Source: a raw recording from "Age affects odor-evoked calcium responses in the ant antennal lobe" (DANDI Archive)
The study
The authors image odour-evoked calcium signals in the antennal lobe of living clonal raider ants (Ooceraea biroi), and ask whether odour coding differs between young, nurse-like ants (about two weeks old) and older, forager-like ants (about two months old). Ants received five general odorants, two alarm pheromones or the paraffin oil solvent.

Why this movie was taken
It is one of many recordings in that comparison, a solvent control in a 60-day-old worker; it was not selected for what it shows. GCaMP6s (brighter when calcium rises) is in the axons of Orco-positive olfactory sensory neurons, which end in the glomeruli. Right antennal lobe, two-photon; up is lateral, right is anterior. Top row: mean of 4 planes 25-70 µm deep; bottom: 4 planes 85-130 µm. Left: fluorescence; right: dF/F against the first 3 volumes (dark grey no change, brighter a rise, black a fall). 40 volumes, 1.21 s apart, 0 to 47.18 s; 0.385 µm per pixel. Paraffin oil triggered from 2.4 to 7.4 s. Only 8 of 33 planes are used, so some glomeruli are missed. Planes are aligned in x and y only; depth shifts can cause flicker or mottling, and bleaching slow dimming.

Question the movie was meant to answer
Does the calcium signal in an older ant's antennal lobe change around delivery of solvent alone, and if so where and when?

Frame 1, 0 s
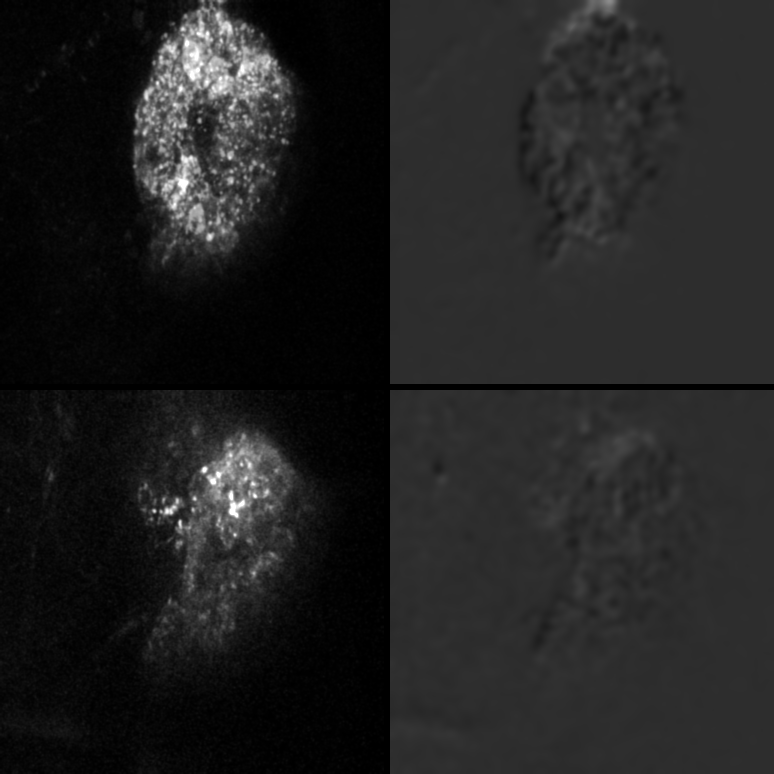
The antennal lobe is at rest, before the solvent is triggered. Odorant receptors on the antenna pair with Orco to form ion channels, so odour binding depolarises the sensory neurons, and spikes reaching their axon terminals open calcium channels and drive transmitter release. In insects generally, axons sharing a receptor converge on one glomerulus, where they contact projection neurons and local interneurons; clonal raider ants have about 500 glomeruli. GCaMP6s here sits only in the sensory axons, so it reports input to the lobe, not what downstream neurons do with it.

In the shallow planes, the axons' resting GCaMP6s signal fills an oval of tightly packed, speckled neuropil around a dim core, probably a region with few labelled terminals. Deeper, the labelled neuropil is dimmer, with bright puncta laterally and a separate small cluster posterior to it. This brightness reflects indicator level and axon density as well as calcium, so it does not by itself mean activity.

No glomerulus stands out as active: dF/F is near zero, as expected within the baseline. Paired light and dark edges, and the brighter lateral tip, probably reflect slight tissue movement. Paraffin oil now tests whether solvent, airflow or valve cues alone recruit these axons.

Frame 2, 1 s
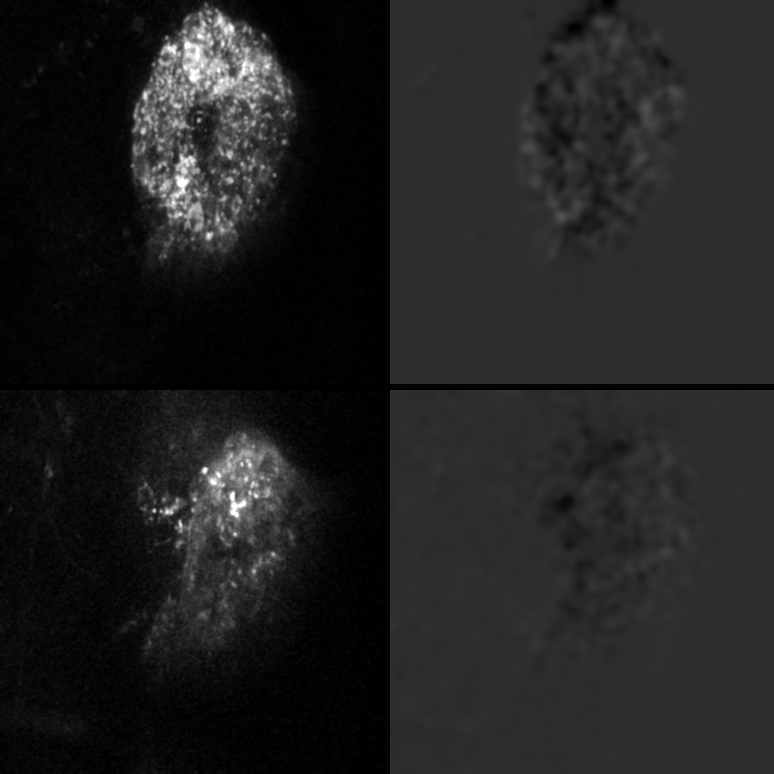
The sensory axons are still at rest before the solvent trigger, and no glomerulus has gained a compact, lasting calcium rise. What changed is more likely the brain's position than its input. The extra signal beyond the lateral tip of the shallow neuropil is gone, and the tip now reads below baseline. It lay where the lobe meets the edge of the field, so its loss more likely marks the lobe moving fully back into view than terminals falling silent, and its presence a moment ago has raised the baseline there. The posterior margin has reversed the other way, from dark to faintly light. Deeper, the posterior cluster of puncta and the lateral rim have dipped slightly, while the bright puncta keep their arrangement.

Opposite changes along borders fit slight tissue movement, probably from haemolymph pulsation or muscle activity in the living ant. Spontaneous firing could add small fluctuations, but would be expected to follow glomerular territories rather than the lobe's outline. Because this volume helps define the baseline, early deviations also partly offset one another. Later solvent effects must exceed this flicker and persist within a glomerulus.

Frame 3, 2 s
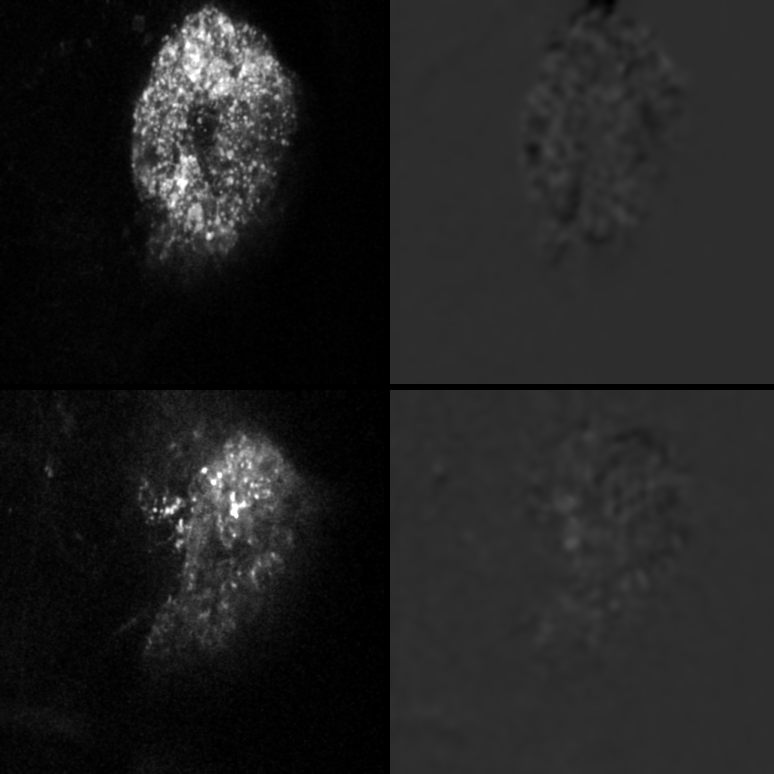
The sensory axons show no clear response as the paraffin oil is triggered. The strongest deep change is small: two bright puncta at the posterior margin of the deep neuropil, just medial to the posterior cluster, rise about 10-15% above baseline. The cluster itself goes from a dip to slightly above baseline without changing its arrangement, so a brain movement could account for both, although the start of a response in the pair cannot be excluded. Elsewhere the earlier fluctuations reverse or fade. In the shallow neuropil the coarse mottling weakens and the faintly raised anterior margin slips slightly below baseline.

Little evoked signal would be expected yet. Vapour or airflow must still reach the antenna, and GCaMP6s takes a fraction of a second to brighten after calcium enters the terminals. This volume starts at about the trigger and is also the last one in the baseline, so a response that began at once would raise the baseline and look smaller than it is. The next volumes give the first independent test of the solvent.

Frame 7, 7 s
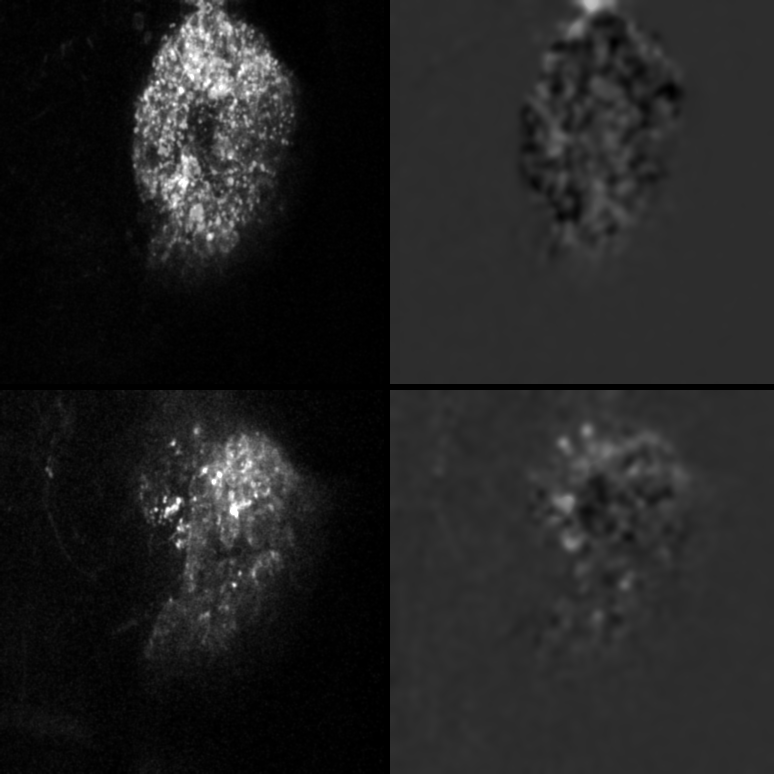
A few sensory terminals may respond weakly while the solvent is delivered. In the pair of puncta at the posterior margin of the deep neuropil, the more medial punctum rises to about 27% above baseline at 4-5 s and its neighbour to about 16%. At 5 s the rest of the lobe is close to its starting position and the puncta keep their shape, which favours calcium entry over displacement. Solvent vapour, humidity or airflow could all be the trigger; in honey bees, air pulses alone activate glomeruli (PMC8691435). The case is weak, because the same punctum already varied by 10-15% in the baseline volumes and dips to 16% at 6 s.

Movement then confuses the picture. At 4 and 7 s the lobe shifts about 3 µm laterally, pushing its tip past the edge of the field, so the brightening at the lateral tip is not activity. At 7 s both depths also change together: the shallow neuropil becomes mottled, mostly below baseline, and new puncta appear posterolateral to the deep neuropil beside a darkened patch. The pair peaks at about 39% and the posterior cluster brightens in that same volume. Structures entering view as neighbours fade fit displacement in depth, so the pair's peak is not a clean measure of calcium. The ant may have moved spontaneously or reacted to the airflow; one trial cannot tell.

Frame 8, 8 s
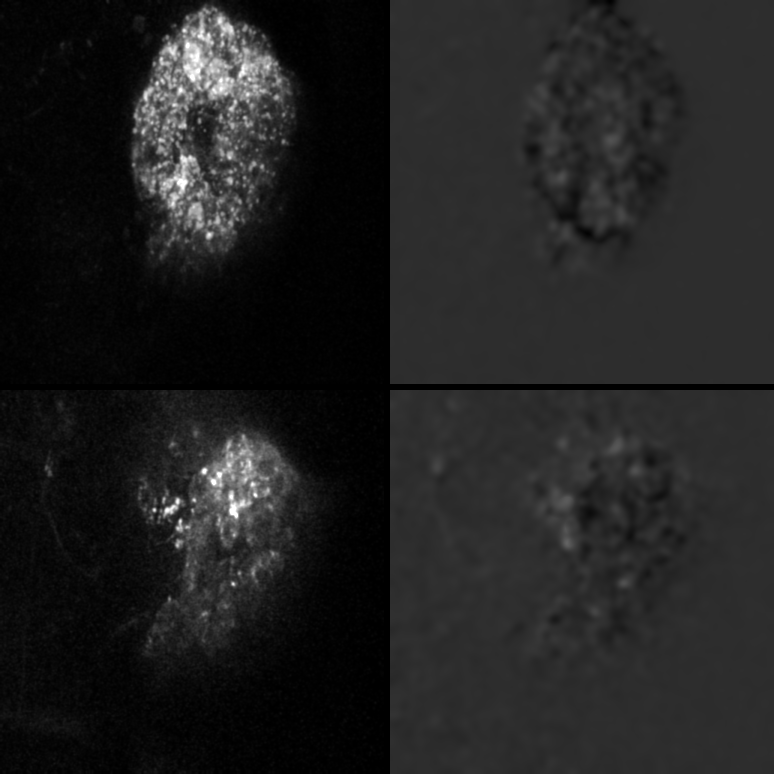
The antennal lobe is partly settling back from the displacement at 7 s as delivery ends, and the possible weak input at the posterior margin of the deep neuropil is still there. The more medial of the paired puncta stays about 22% above baseline and its neighbour about 12%. The posterior cluster beside them is also modestly raised, next to darkened neuropil, so leftover displacement, slow GCaMP6s decay and continued weak firing all remain possible.

In the shallow neuropil the lateral tip is back inside the field, mottling across the oval softens and a dark crescent forms along the medial margin. Darkening along one edge would not follow from calcium clearing out of active terminals, so the brain has probably moved partly back through the planes without fully regaining its starting position. Deeper, the posterolateral puncta that had just appeared nearly vanish, which marks them as positional. No new compact rise accompanies valve closure.

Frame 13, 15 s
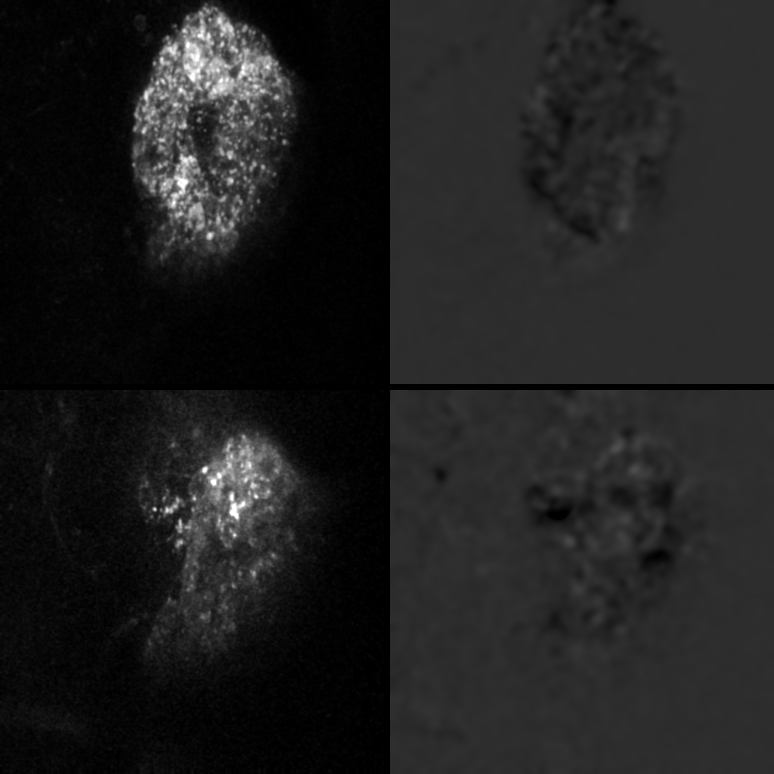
The possible weak input at the posterior margin of the deep neuropil fades only slowly in the seven seconds after solvent delivery ends, and no delayed response appears elsewhere. The more medial of the paired puncta is still about 20% above baseline at 10-11 s and about 10% at 13-15 s, while its neighbour is back near baseline by 11 s. Such a decline would fit lingering vapour or slow calcium clearance, but the brain is probably still shifting in depth, so it is not conclusive. The shallow neuropil has one more brief disturbance at 11 s, when strong light and dark mottling and a dark medial margin appear together and then largely fade by the next volume. That is too scattered and short-lived for activity within a glomerulus.

The posterior cluster separates from the pair: it is near baseline at 10 s, partly raised again at 11 s, then progressively below baseline from 12 to 15 s as its puncta dim. A punctum on the thin strand farther posterior darkens over the same seconds, and a patch at the anterior edge of the deep neuropil is dark by 15 s. Loss from such separate structures favours slow drift out of the planes, although reduced resting calcium, for example through presynaptic inhibition, cannot be excluded.

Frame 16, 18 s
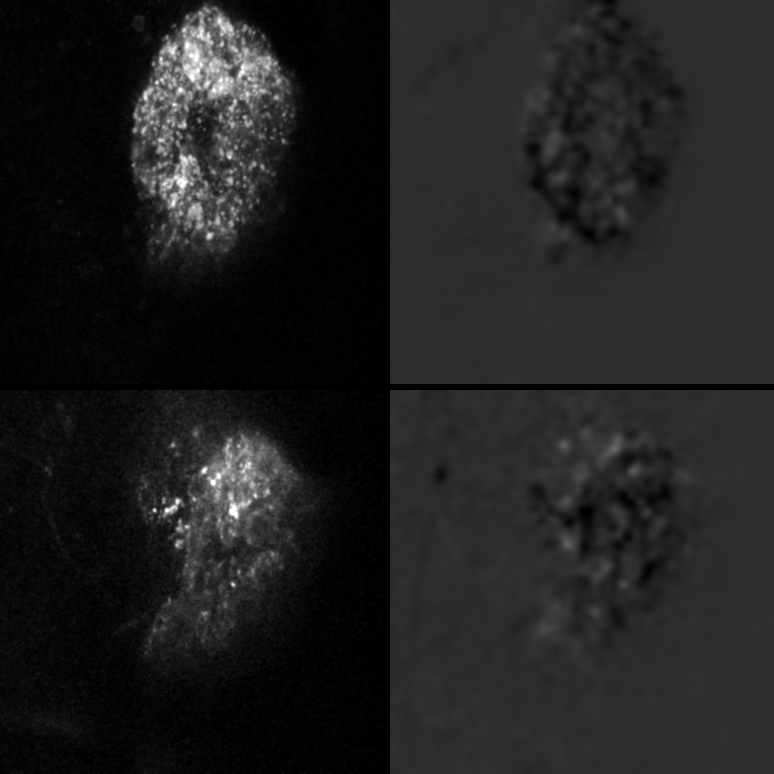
The brain is probably being displaced in depth again, repeatedly this time, while no new glomerulus becomes active about 11 s after delivery ended. At 16 s mottling breaks out across both depths, and the posterolateral puncta that surfaced at 7 s reappear. They fade at 17 s and return at 18 s, as the deep neuropil darkens again and a dim gap opens across its middle. The same structures coming and going suggest the tissue is moving between similar positions, perhaps through muscle contractions, although no behaviour is visible here.

The posterior cluster brightens with those puncta at 16 and 18 s and darkens between, so its earlier decline was not a steady loss; this favours movement over presynaptic inhibition. The more medial of the paired puncta beside it behaves differently, holding at about 20% above baseline in all three volumes. Its rise is therefore not simply following these jumps, but it has grown again since 15 s without any stimulus, so drift into better focus is also possible. The strand punctum stays dark throughout, so local drift or reduced calcium remains possible there. Shallow neuropil stays mottled, darkest medially. A weak rise of up to 10% at the deep neuropil's medial end at 17-18 s must persist through further movement to suggest activity.

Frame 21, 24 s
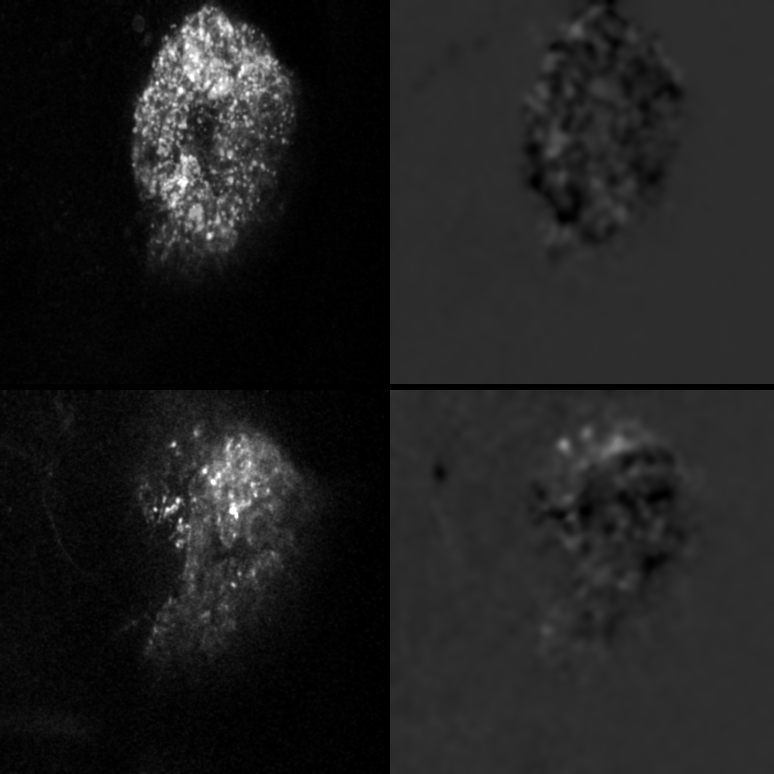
The brain probably settles, then is displaced again into much the same position, and no new glomerulus becomes active up to 17 s after delivery ended. From 19 to 22 s the shallow mottling softens, leaving neuropil slightly below baseline with a dark posteromedial margin; that broad dimming fits bleaching or residual drift. At 23 s coarse mottling returns abruptly and remains at 24 s, while the deep posterolateral puncta, faint in between, brighten again as they did at 16 and 18 s. Their return together with the shallow mottling supports repeated movement.

The deep lateral rim strengthens from 21 s, before the jump, and stays raised. Spontaneous calcium entry is possible, but the darkened band beside it makes slow drift or tilt more likely, and its lateness argues against solvent. Two weaker rises also last through the settling and the jump: the medial end of the deep neuropil stays about 7-11% above baseline, and the more medial of the paired posterior puncta about 12-24%. Persistence alone does not make them activity, since slow drift could hold them in better focus. The strand punctum stays dark.

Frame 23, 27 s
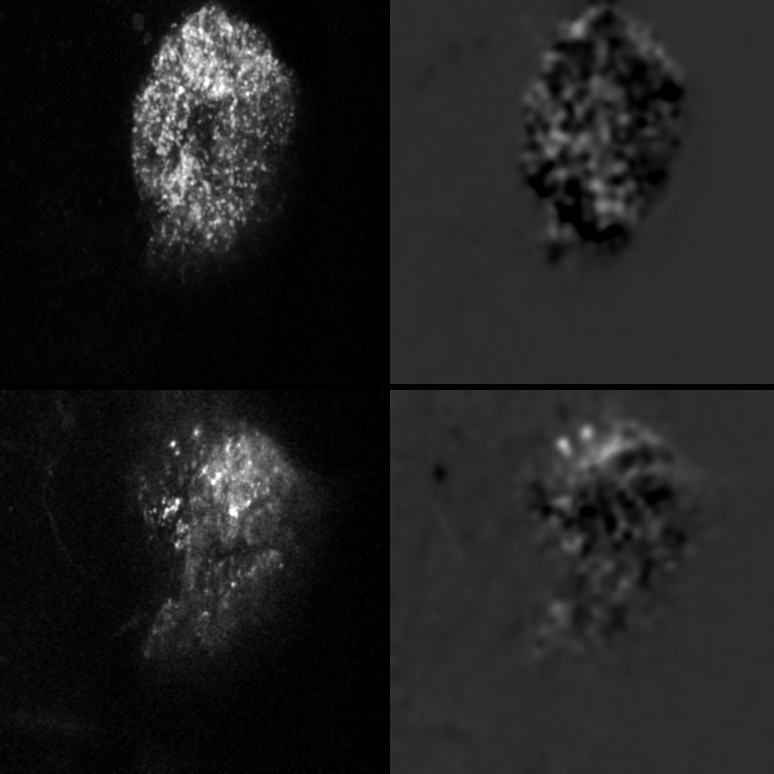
The brain is probably moving further into the displaced position it reached at 23 s, rather than rebounding as before, and no new glomerulus becomes active about 20 s after delivery ended. In the shallow neuropil, the patchy medial loss seen at 24 s grows at 25 s and joins into a continuous dark band along the medial and posteromedial margin by 27 s. Faint rises along the lateral and anterolateral edges accompany it. Loss on one side with gain on the other fits a lobe shifting or tilting through the planes. Reduced calcium in the medial terminals could darken that margin, but would not explain the rest.

Deeper, the posterolateral puncta and lateral rim brighten together by 25 s and then hold, while the dim gap across the neuropil sharpens. The rim's rise alongside those puncta further favours movement over spontaneous calcium entry. At the deep medial end, a second patch brightens with the displacement beside the one already raised, so it is probably positional. The more medial of the paired posterior puncta stays about 17% above baseline, unchanged by a displacement this large.

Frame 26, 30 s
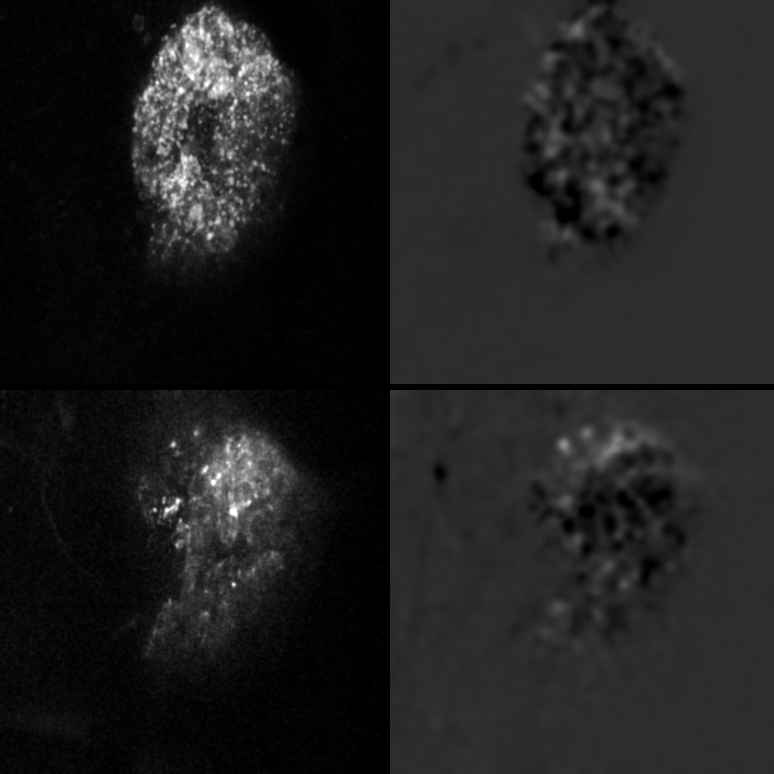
The brain probably holds its displaced position until 29 s, then moves partly back toward its starting depth by 30 s, with no new glomerular activity nearly 23 s after delivery ended. Through the hold, the shallow medial dark band and the deep posterolateral puncta and lateral rim barely change. At 30 s the medial band breaks up, the raised patch beside it fades, and the puncta and rim dim; in the deep neuropil the gap also becomes less distinct.

Gains and losses shrinking together, at both depths and within about one volume, fit a mechanical return better than calcium clearance, which would lower raised terminals but not refill darkened ones. The return is incomplete: the posteromedial shallow margin and central deep neuropil stay below baseline, probably from residual displacement, perhaps with some bleaching. The more medial of the paired posterior puncta, raised since delivery, loses most of its excess over these seconds, from about 18% at 28 s to 6% at 30 s. The fall begins at 29 s, before the release, so calcium decay or slow drift is as likely as the jump. The strand punctum remains dark through both hold and release, so its loss is not tied to these jumps; lasting local drift or lower calcium both remain possible.

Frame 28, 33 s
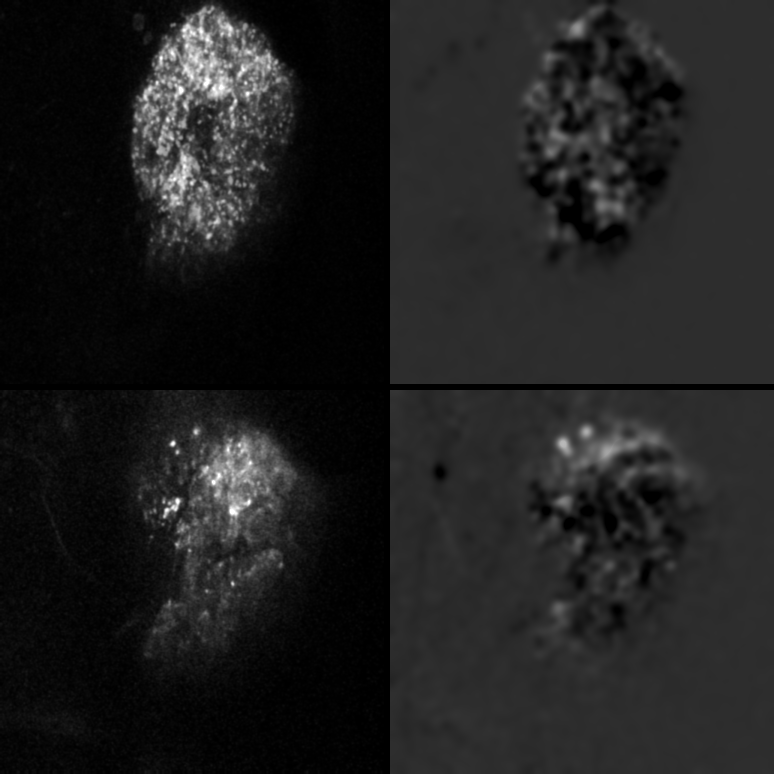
The brain probably pauses in its partly returned position until 31 s, then is displaced again by 33 s, with no new glomerular activity about 25 s after delivery ended. At 33 s, the shallow medial and posteromedial margin darkens back into a nearly continuous band, and the raised patch beside it regains strength. Deeper, the posterolateral puncta and lateral rim brighten in the same volume, and the dim gap across the neuropil sharpens.

This is the 30 s release run in reverse, reproducing much of the 23-29 s pattern. Coordinated firing could raise the puncta, rim and shallow patch together, but would not readily restore the same dark band and gap, so repeated movement between preferred positions, perhaps driven by muscle, remains more likely. The patch beside the band is the most glomerulus-like rise in the shallow planes, yet it follows the displacement. The paired posterior puncta do not brighten with it. The strand punctum stays dark throughout, still independent of these jumps.

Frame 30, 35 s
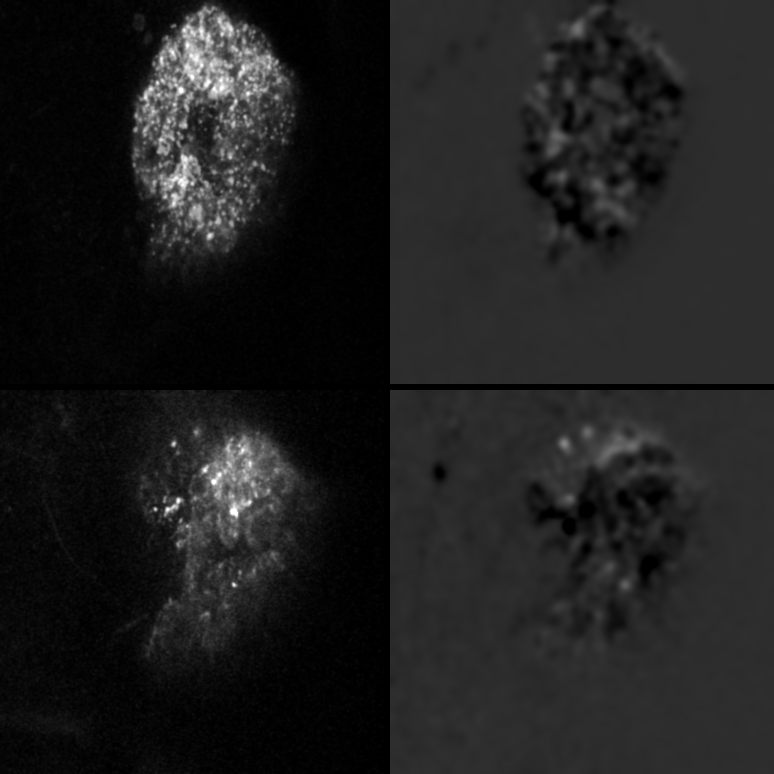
The brain probably holds its displaced position through 34 s and then moves partly back by 35 s, with no new glomerular activity nearly 28 s after delivery ended. This hold is much shorter than the one at 23-29 s, so the movement has no fixed duration.

In the shallow neuropil, the medial dark band thins and the raised patch beside it fades in the same volume. Deeper, the posterolateral puncta, lateral rim and medial patch weaken together. That repeats the 30 s release, and the patch's second fall alongside the refilling band makes glomerular firing there still less likely.

The labelled streak bordering the deep gap also fades, leaving a dark spot at the anterior edge, where a patch darkened at 15 s. Its loss fits tissue leaving the planes, though lower calcium in those terminals is possible. The posterior cluster's surroundings and the strand punctum remain below baseline, so the return is incomplete.

